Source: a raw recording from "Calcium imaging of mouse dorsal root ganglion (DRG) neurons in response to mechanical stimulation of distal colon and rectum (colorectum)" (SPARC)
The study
The authors harvest mouse colorectum with spinal nerves and attached DRGs (T12 to S1), keep them in warm Krebs solution, stimulate the colorectum mechanically and then chemically, and image whole ganglia to learn which neurons respond and where they lie.

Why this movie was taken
It is one of many recordings made to survey ganglia, animals and stimuli; nobody chose it for what it shows. It is the T13 ganglion of mouse 20200625 (female, 25.1 weeks, saline group). VGLUT2 sensory neurons express GCaMP6f (brighter when calcium rises); only a small share serve the colon. The stimulus, read from the file name, is probably graded distension (steps from 15 to 60 mmHg); onset times are not recorded. Top: widefield fluorescence, reduced in size. Bottom: the same field, aligned, showing each spot's rise over baseline relative to its surroundings (black none, white 4%), lightly smoothed in space and time. It hides field-wide changes; focus shifts, movement or debris can light it up, and rings or crescents when tissue shifts are probably dust. 175 frames, one in 12 of 2100, so brief events can be missed. No time stamps (complete recordings in this series last about 30 to 35 s); scale not recorded.

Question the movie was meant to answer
Do any neurons in this ganglion change their calcium signal during the recording, and if so which, when and for how long?

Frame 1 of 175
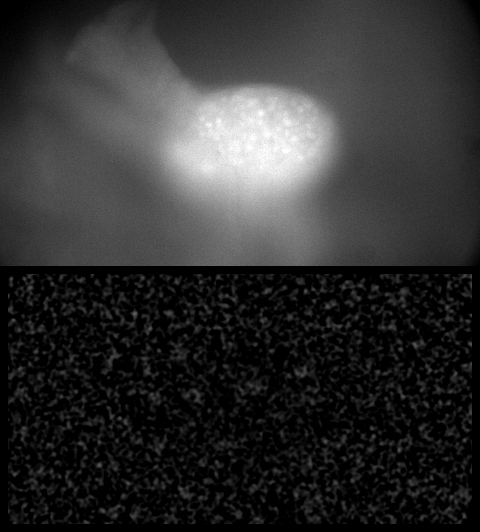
The T13 ganglion is at rest, with no soma showing a calcium rise that stands clearly apart from its surroundings. It is the oval body packed with sensory cell bodies, with a nerve or root trunk fanning out from one end. The rise map holds only fine grain, no stronger over the ganglion than over empty bath. Some somata are brighter than their neighbours in the raw image, but one frame cannot separate higher GCaMP6f expression or better focus from higher resting calcium. Single somata resolve on one part of the dome; elsewhere they blur together, so responses there could be missed.

Each DRG neuron is pseudounipolar: one axon splits into a branch to the periphery and another to the spinal cord. In colonic afferents generally, stretch opens mechanosensitive channels in endings in the gut wall, and spikes travel to the ganglion. Spikes that invade the soma open voltage-gated calcium channels, and GCaMP6f reports the entry. In a similar colorectum-DRG preparation one spike raised somatic GCaMP6f by more than 3%, and the signal returned to baseline in 1 to 2 s (PMC6513768). Because DRG somata have almost no synapses between them, a lit soma would most likely reflect activity in its own axon.

Distension, if that is the stimulus, asks which of these cells serve the colon and at what pressure they fire. Tracing from mouse distal colon labels mostly L6 neurons and far fewer in T13 (PMC11263295), so I would expect few responders, or none.

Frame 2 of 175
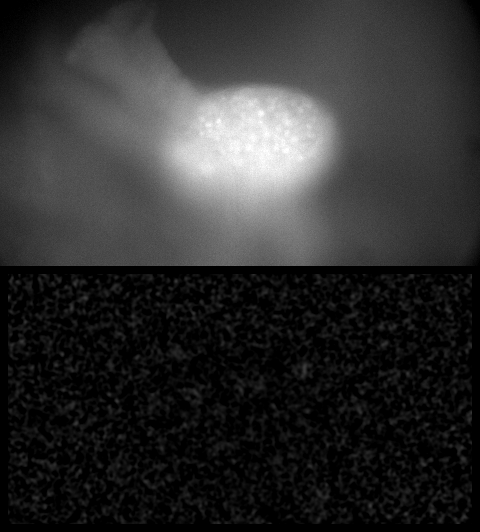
The ganglion stays quiet apart from one place: a soma-sized patch on the dome's margin, on the side away from the fanning trunk, already carries a weak rise of about 0.7%, stronger than anything over the bath. It is about as strong in both frames, so if it is a neuron, its calcium was raised before the recording began rather than starting now. Elsewhere the rise map has become fainter over ganglion and bath alike, which points to noise settling rather than neurons falling silent together.

If this recording ran the usual 30 to 35 s, only about 0.2 s has passed. That is long enough for GCaMP6f to begin reporting a burst of spikes, but too short to say much about the ganglion's resting activity. The rise is much smaller than a single spike gives in a focused soma, so out-of-focus dilution or a non-neural cause remains possible. Either the stimulus has not begun, or no other visible T13 neuron has yet been driven hard enough to show; without onset times, these cannot be separated.

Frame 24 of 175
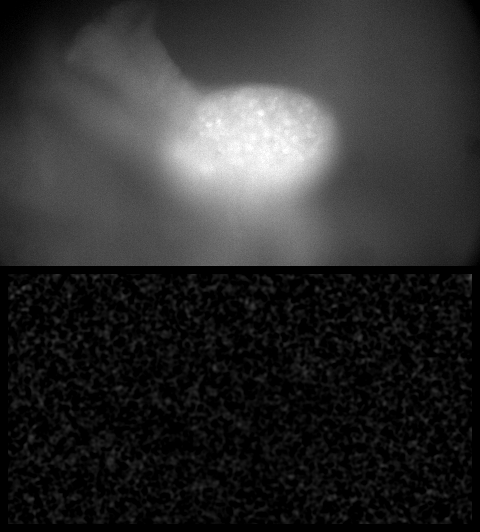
A neuron, or two touching ones, at the dome's margin away from the trunk probably held raised calcium for most of the first 4 s, if the usual recording length applies, and then let it fall. The patch stays in one place at about 0.6 to 0.9%, is strongest near frame 11, is still about 0.7% at frame 20, and drops to 0.4 to 0.5% by frames 22 to 24. It is soma-wide but elongated, which fits two neighbours or one cell blurred at the edge.

No bath spot stays raised this long, so this is not noise. The tissue also held still through the interval and the neighbouring somata stayed equally sharp, so movement or focus is a weak explanation for the fall. Low ongoing firing that slowed, with pumps and stores clearing the calcium, is the likelier one. Local bleaching cannot be excluded.

Because the rise was present from the first frame and only waxes slightly before fading, it gives no evidence of a response to distension beginning here. The rest of the ganglion shows no clear responder.

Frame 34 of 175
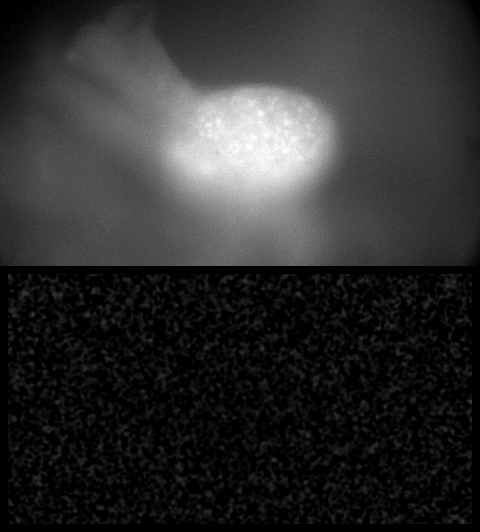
A neuron at the dome's trunk-side margin probably shows a small, brief calcium rise. Its soma-sized spot emerges around frame 24, climbs to about 0.8% at frame 28 and is back in the grain by frame 30, roughly 1 s at the usual recording length. That is within the 1 to 2 s a single spike's GCaMP6f signal takes to clear in somata of a similar preparation (PMC6513768), so one or a few spikes would suffice, although the rise is smaller than a focused soma would give.

The tissue settles into a very slightly different position during the same frames, so movement at the ganglion's edge is an alternative, and I would watch that place for a repeat. A distension-driven colonic afferent would be expected to hold or renew its signal while pressure lasted, and this one does not.

The earlier patch on the far side of the dome lingers at about 0.5% to frame 26 and then fades away, so that cell's calcium has returned to rest.

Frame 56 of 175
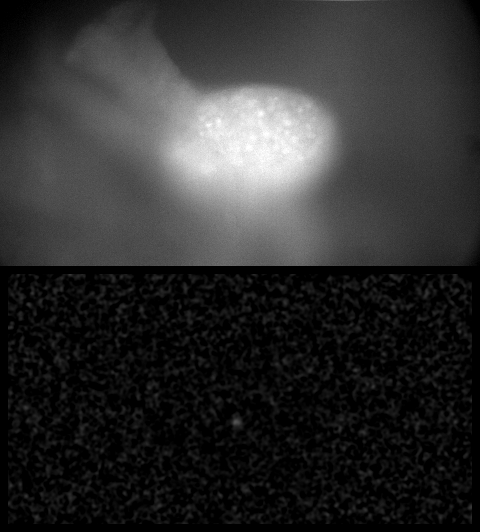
One neuron near the middle of the ganglion, where the sharply resolved somata give way to blurred ones, has become the clearest candidate responder so far. Its soma-sized spot appears at frame 47, holds at about 0.8% to frame 51, drops by about 40% at frames 52 to 53 without reaching rest, and recovers to about 1% by frames 55 to 56. At the usual recording length, the two rises begin a little over 1 s apart.

The partial dip fits a neuron whose firing slowed and then resumed before its calcium had cleared. The rise is below the 3% or more that one spike gives in a focused soma (PMC6513768), probably because out-of-focus light from neighbouring cells dilutes it. The tissue has shifted very slightly, yet the signal is a compact blob rather than an edge, so movement alone is a weaker explanation.

A second, much smaller spot at the dome's upper margin creeps up from about frame 40 and sits at 0.5 to 0.7% through frame 53. Its slow climb over many frames is unlike a burst of spikes; low-rate firing or slow local drift could give it. A trunk-side spot close to the earlier candidate is faintly raised at frames 45 to 48.

A colonic afferent reaching its distension threshold could begin as the middle neuron does, but so could spontaneous firing.

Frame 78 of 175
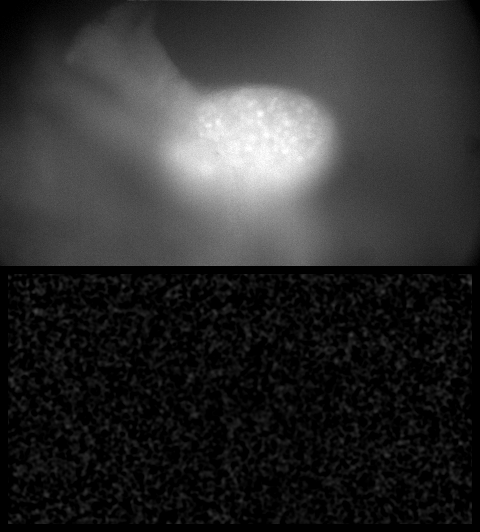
The neuron near the middle of the ganglion shows a sustained calcium episode: its soma signal strengthens after frame 56 to about 1.4% at frame 61, stays near or above 1% to about frame 72, weakens through frames 74 to 77 and nearly reaches the grain at frame 78. Counted from its restart near frame 54 that is 4 to 5 s at the usual recording length, or 5 to 6 s from its first rise at frame 47. A single spike's signal would clear in 1 to 2 s, so the neuron probably kept firing and then stopped or slowed, letting pumps and stores clear its calcium. A faint start followed by one longer discharge fits better than separate short bursts.

In a similar preparation each pressure step lasts 5 s (PMC6513768), so one step could produce an episode of this length, but spontaneous firing fits too. The ganglion jitters slightly in this interval, though the signal stays a compact blob without a crescent, which argues against tissue movement.

Two weaker spots accompany it. The one at the dome's upper margin, slowly raised since about frame 40, stays at 0.6 to 0.8% to frame 64 and is faintly up again at frames 70 to 73. A trunk-side spot near the earlier candidate rises to about 0.6% at frames 63 to 66. Both remain unproven.

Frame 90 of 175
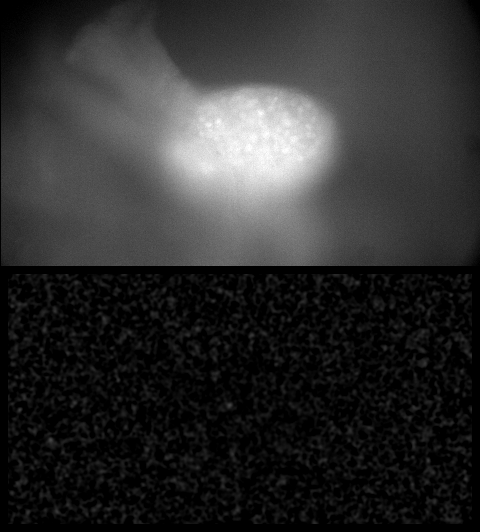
Two neurons on the dome now show brief calcium rises, partly overlapping. The first, near the dome's trunk-side margin, is up from frame 79, holds at about 0.7% through frame 86 and falls away at frames 87 to 88, about 1.5 to 1.8 s at the usual recording length. It lies nearly one soma width from the candidate of frames 24 to 29, so it may be a neighbour rather than the same cell. The second, among the sharply resolved somata farther from the trunk, is compact and clearer: it rises between frames 82 and 84, peaks at about 1.3% at frame 86, and is back in the grain by frame 90, lasting 1.2 to 1.4 s.

These durations match the 1 to 2 s that somatic GCaMP6f needs to clear after a spike in a similar preparation (PMC6513768), so one spike or a short burst would suffice for the second neuron; the first, with its flatter top, may have fired several. Closely timed rises could reflect a shared pressure step, but chance spontaneous firing is also possible.

At frame 90 a faint spot appears about two soma widths from the earlier middle responder, toward the dome, so it is not that cell restarting. Spots off the ganglion are just as strong in this one frame.

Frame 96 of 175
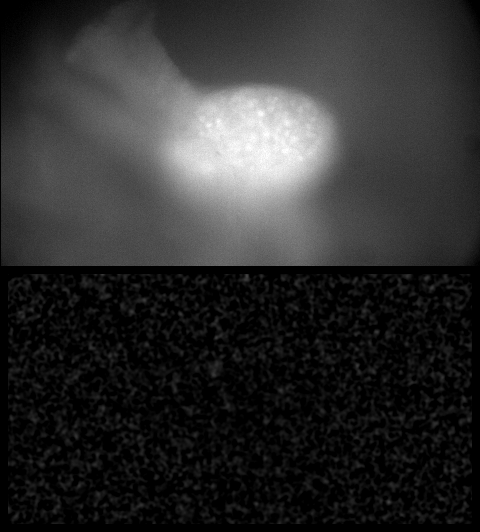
A spot on the dome, about two soma widths from the neuron that fired in the long episode, carries a small calcium-like rise. It holds its place from frame 90, reaches about 0.85% at frame 92, is still 0.7% at frame 93 and sinks to about 0.5% by frames 95 to 96, roughly 1 s at the usual recording length. If it is a soma, one spike or a few would suffice. It is smaller than the other responders and sits at the end of a faint crescent, and the tissue jitters slightly in these frames, so dust or movement is a real alternative. The neuron with the long episode itself stays at rest.

The neuron that fired farther from the trunk shows a weak second rise, about 0.55% at frames 94 to 96, in the same place as its first. Less than half the size of the first, it fits a single extra spike or a very short burst after the main one.

A diffuse, faint patch flickers at the dome's trunk-side margin around frames 91 to 92 and again at 95 to 96. It lies near the earlier candidates there, but its blurred form on the ganglion's edge could equally come from slight tissue movement.

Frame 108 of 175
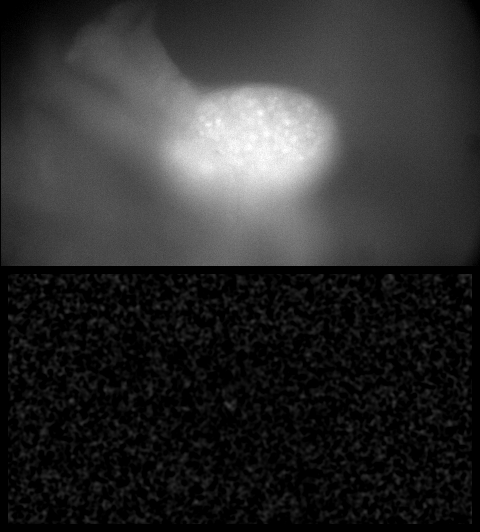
The spot two soma widths from the long-episode neuron rises a second time after a pause. It sinks to about 0.3% by frames 98 to 101, is up by frame 103, dips slightly near frame 106 and is about 0.7% at frame 108, when it is the clearest point over the ganglion. A neuron firing a few spikes at intervals could do this. At several of these frames, however, the spot is drawn out into a short crescent while the tissue jitters, so a fixed imaging flaw exposed by movement fits about as well. The long-episode neuron itself shows no return.

The neuron farther from the trunk gives a third small rise, about 0.6% at frames 101 to 102. Its three rises come in one place a little over 1 s apart, the second and third about half the size of the first. Fewer spikes after an initial burst would explain this, as spontaneous firing or as a gut afferent hovering near threshold; without pressure times, these cannot be separated.

The trunk-side patch is gone by frame 98, within about 0.4 s at the usual recording length, and has not clearly returned, so it adds little evidence of firing. There is no sign of group recruitment.

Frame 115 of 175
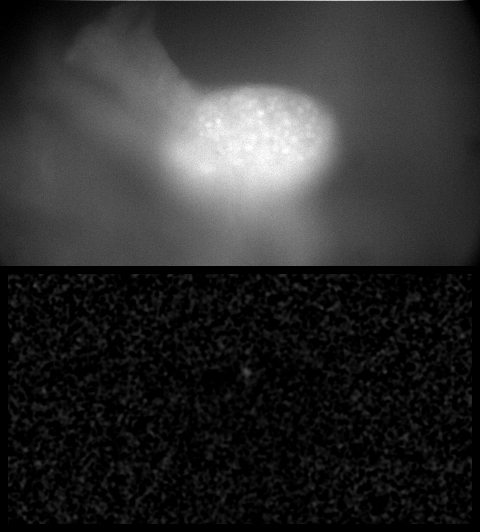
A different neuron, in the upper part of the dome among the sharply resolved somata, has probably begun to fire. Its spot is absent at frame 111, about 0.8% at frame 112 and close to 1% at frames 113 to 115, so its calcium rose within about 0.4 s at the usual recording length, fast enough for one or a few spikes opening voltage-gated calcium channels. The signal stays in one place and is the strongest point over the ganglion, though far below 4%. A small shift of the tissue by frame 115 leaves movement possible, but the spot was there before that.

The weaker spot near the long-episode neuron holds at about 0.7% through frame 112, falls at frame 113 and is gone by frame 115, so it overlaps the new rise only briefly. If it is a neuron, its firing stopped as the other began. The near-succession gives little support for one pressure step recruiting both cells, although different thresholds could also stagger them, and the weaker spot may not be neural at all.

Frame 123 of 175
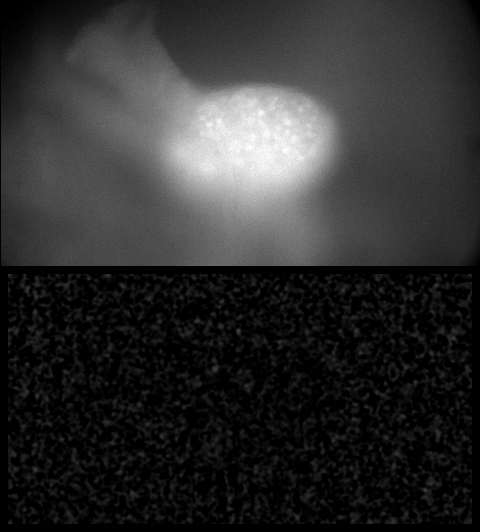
The neuron in the upper part of the dome has finished its brief calcium episode. Its soma signal is about 0.8% at frame 116, 0.6% at frame 118 and lost in the grain by frames 119 to 120. Counting from its appearance at frame 112, it was active for 1.2 to 1.4 s at the usual recording length, and the fade took a little under 1 s. Somatic GCaMP6f in a similar preparation returns to baseline 1 to 2 s after a spike (PMC6513768), so the neuron probably fired once or in one short burst and stopped, after which pumps and stores cleared its calcium. The fixed position and smooth decline favour firing over tissue movement, though the rise was small.

An afferent held above its pressure threshold would more likely sustain its discharge, so this fits spontaneous firing or a rapidly adapting ending equally well. From frame 119 the ganglion is quiet again, and the middle neuron does not restart. A weak spot of about 0.5% at the trunk-side margin at frame 123 lies close to the earlier candidates there.

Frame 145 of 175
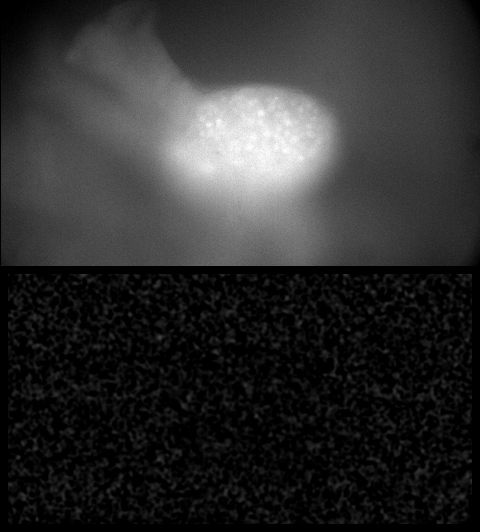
The ganglion is close to rest: for about 4 s at the usual recording length, no neuron produces a strong compact calcium rise, and neither the middle neuron nor the two dome neurons fire again.

At the trunk-side margin the faint spot seen at frame 123 fades after frame 125, and the place is weakly raised again, at 0.4 to 0.5%, at frame 128 and around frames 134 to 138. Repeats in one neighbourhood make pure noise unlikely, but they are too weak to tell one neuron's occasional spikes from movement at the ganglion's edge.

A diffuse patch also appears in the blurred, trunk-side part of the ganglion below the resolved somata. It stands at 0.5 to 0.65% from about frame 127 to 136, is fading by frame 139 and is only fitful by frame 143. A deeper, out-of-focus neuron firing slowly could spread its signal this way. The whole ganglion, however, sits displaced by under a tenth of a soma width over nearly the same stretch, and faint crescents appear elsewhere on it, so movement is at least as likely and I would not count it.

Rising distension would be expected to sustain firing or recruit more colonic afferents. This quiet therefore weakens a progressive pressure response, though pressure may have been released or held below threshold.

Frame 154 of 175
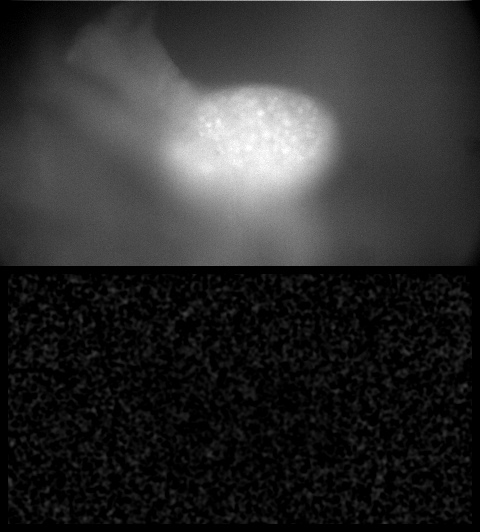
The ganglion stays at rest for about another 2 s at the usual recording length, and none of the neurons that fired earlier produces a compact calcium rise again. The resolved somata keep their places and relative brightness, so a large focus change is unlikely to be hiding a strong response there.

In the blurred part of the ganglion below the resolved somata, a diffuse, faint patch is visible at frames 148 to 149, near the patch seen up to frame 138. It is lost by frame 151, and a fainter point slightly lower down at frames 153 to 154 barely exceeds the grain. One out-of-focus neuron firing a few spikes at intervals could do this, but the uneven shape and slight change of place fit small movement of bright, blurred cells at least as well, so I would not count it.

With no renewed or added firing, these frames give no support for progressive recruitment of colonic afferents, though the pressure here is unknown.

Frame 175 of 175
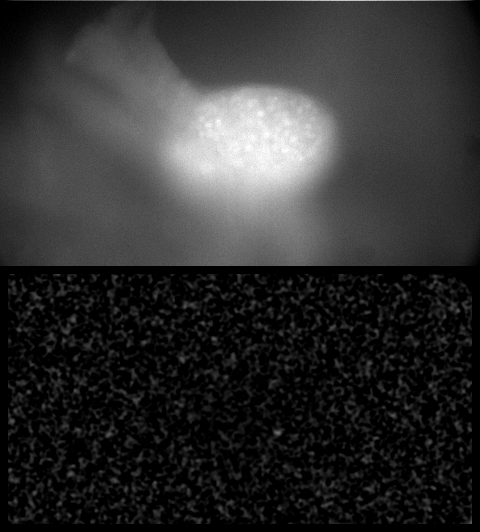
The ganglion stays mostly quiet over the last roughly 4 s at the usual recording length, with two signs of activity. At the dome's trunk-side margin a faint spot of 0.4 to 0.55% comes and goes from about frame 156 to 170 and is up again at frames 173 to 175. It lies near the earlier candidates there, so a neuron may be firing a few spikes at intervals, though slight movement at the edge could do the same. The second sign is stronger: among blurred somata just below the resolved ones, on the side away from the trunk, a compact spot is faint from about frame 171, reaches 0.9% at frame 174 and 1.2% at frame 175. It is about five soma widths from the middle neuron, so it is a different cell, probably beginning to fire as the recording ends. The grain is stronger in the last frame, but the spot already stood out one frame earlier; its length cannot be known.

Overall, the middle neuron's episode of about 5 to 6 s is the strongest evidence of firing, followed by brief rises in two other dome neurons and the weaker rise at the dome's far margin during the first 4 to 5 s. This scattered activity fits spontaneous firing at least as well as distension, and without pressure times none can be called a colonic afferent.

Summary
DRG neurons carry signals from peripheral endings toward the spinal cord. Spikes that invade the soma open voltage-gated calcium channels, GCaMP6f brightens, and pumps and stores then clear the calcium. Somata here have almost no synapses between them, so each probably reports its own axon. In a similar preparation one spike gave more than 3% and cleared in 1 to 2 s (PMC6513768). Times assume a recording of 30 to 35 s.

The T13 ganglion was nearly but not wholly quiet. From the first frame a patch at the dome's margin away from the trunk held a rise of 0.6 to 0.9%, fading by about frame 27 (4 to 5 s). A neuron near the middle then rose at frame 47, dipped, and held a sustained episode to frame 77, peaking at 1.4% (5 to 6 s in all, between about 8 and 15 s). Two dome neurons had brief rises of 1.2 to 1.4 s: one farther from the trunk at frames 82 to 88, with two smaller returns near frames 95 and 102, and one in the upper dome at frames 112 to 118. A further neuron below the resolved somata was rising as the recording ended (frames 174 to 175). All rises stayed below 1.5%, and most neurons never visibly changed.

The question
The movie answers this partly. The middle neuron probably raised its calcium for 5 to 6 s (frames 47 to 77), and two dome neurons for a little over 1 s each (frames 82 to 88 and 112 to 118). The far-margin patch (frames 1 to 27) probably reflects one or two neurons already raised at the start. The spot at frames 174 to 175 is probably a neuron, but its length is cut off. Weaker candidates are the trunk-side margin (clearest at frames 25 to 29 and 79 to 87), a slow rise at the upper margin (frames 40 to 64), and a spot two soma widths from the middle neuron (frames 90 to 96 and 103 to 113), which sits on a faint crescent and may be dust exposed by movement.

No empty-bath spot stays raised for five frames, and the main rises have the shape of somata rather than of shifted edges, so noise or movement alone is unlikely for these. They are nonetheless small: in another recording of this ganglion, at a different focus, one neuron rises by about 16% and stays up to the end. Sampling one frame in 12 can miss brief events, and blurred regions may hide further responders. Without onset times, the movie cannot show whether distension caused any of the rises or whether these neurons serve the colon.

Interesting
1. The middle neuron's episode is about as long as one 5 s pressure step of the published protocol (PMC6513768), yet it happened once. In that work low-threshold afferents responded at every step and high-threshold ones at 30, 45 and 60 mmHg, so a single episode fits neither class well if pressure kept rising. Irregular spontaneous firing, or a stimulus that was not graded distension, would fit. Confidence is moderate for the episode and low for its cause. Test: trace that soma in all 2100 frames, then repeat with recorded pressure.

2. The neuron farther from the trunk gave three rises about 1 to 2 s apart, the later two about half the first. This could be a burst followed by single spikes. Confidence is moderate for the first and low for the others. Test: count single transients in all 2100 frames, and compare event times across repeated distensions and undistended controls.

3. Weak signals recurred at the trunk-side margin, in two places nearly one soma width apart (among others frames 25 to 29, 63 to 66, 79 to 87 and 156 to 170). The same place is also raised during the first half of the other recording of this ganglion, which could mean one or two spontaneously active neurons, or an edge prone to movement. Confidence is low. Test: confocal imaging with a calcium-insensitive reference label, and retrograde tracing from the colon to identify their target.

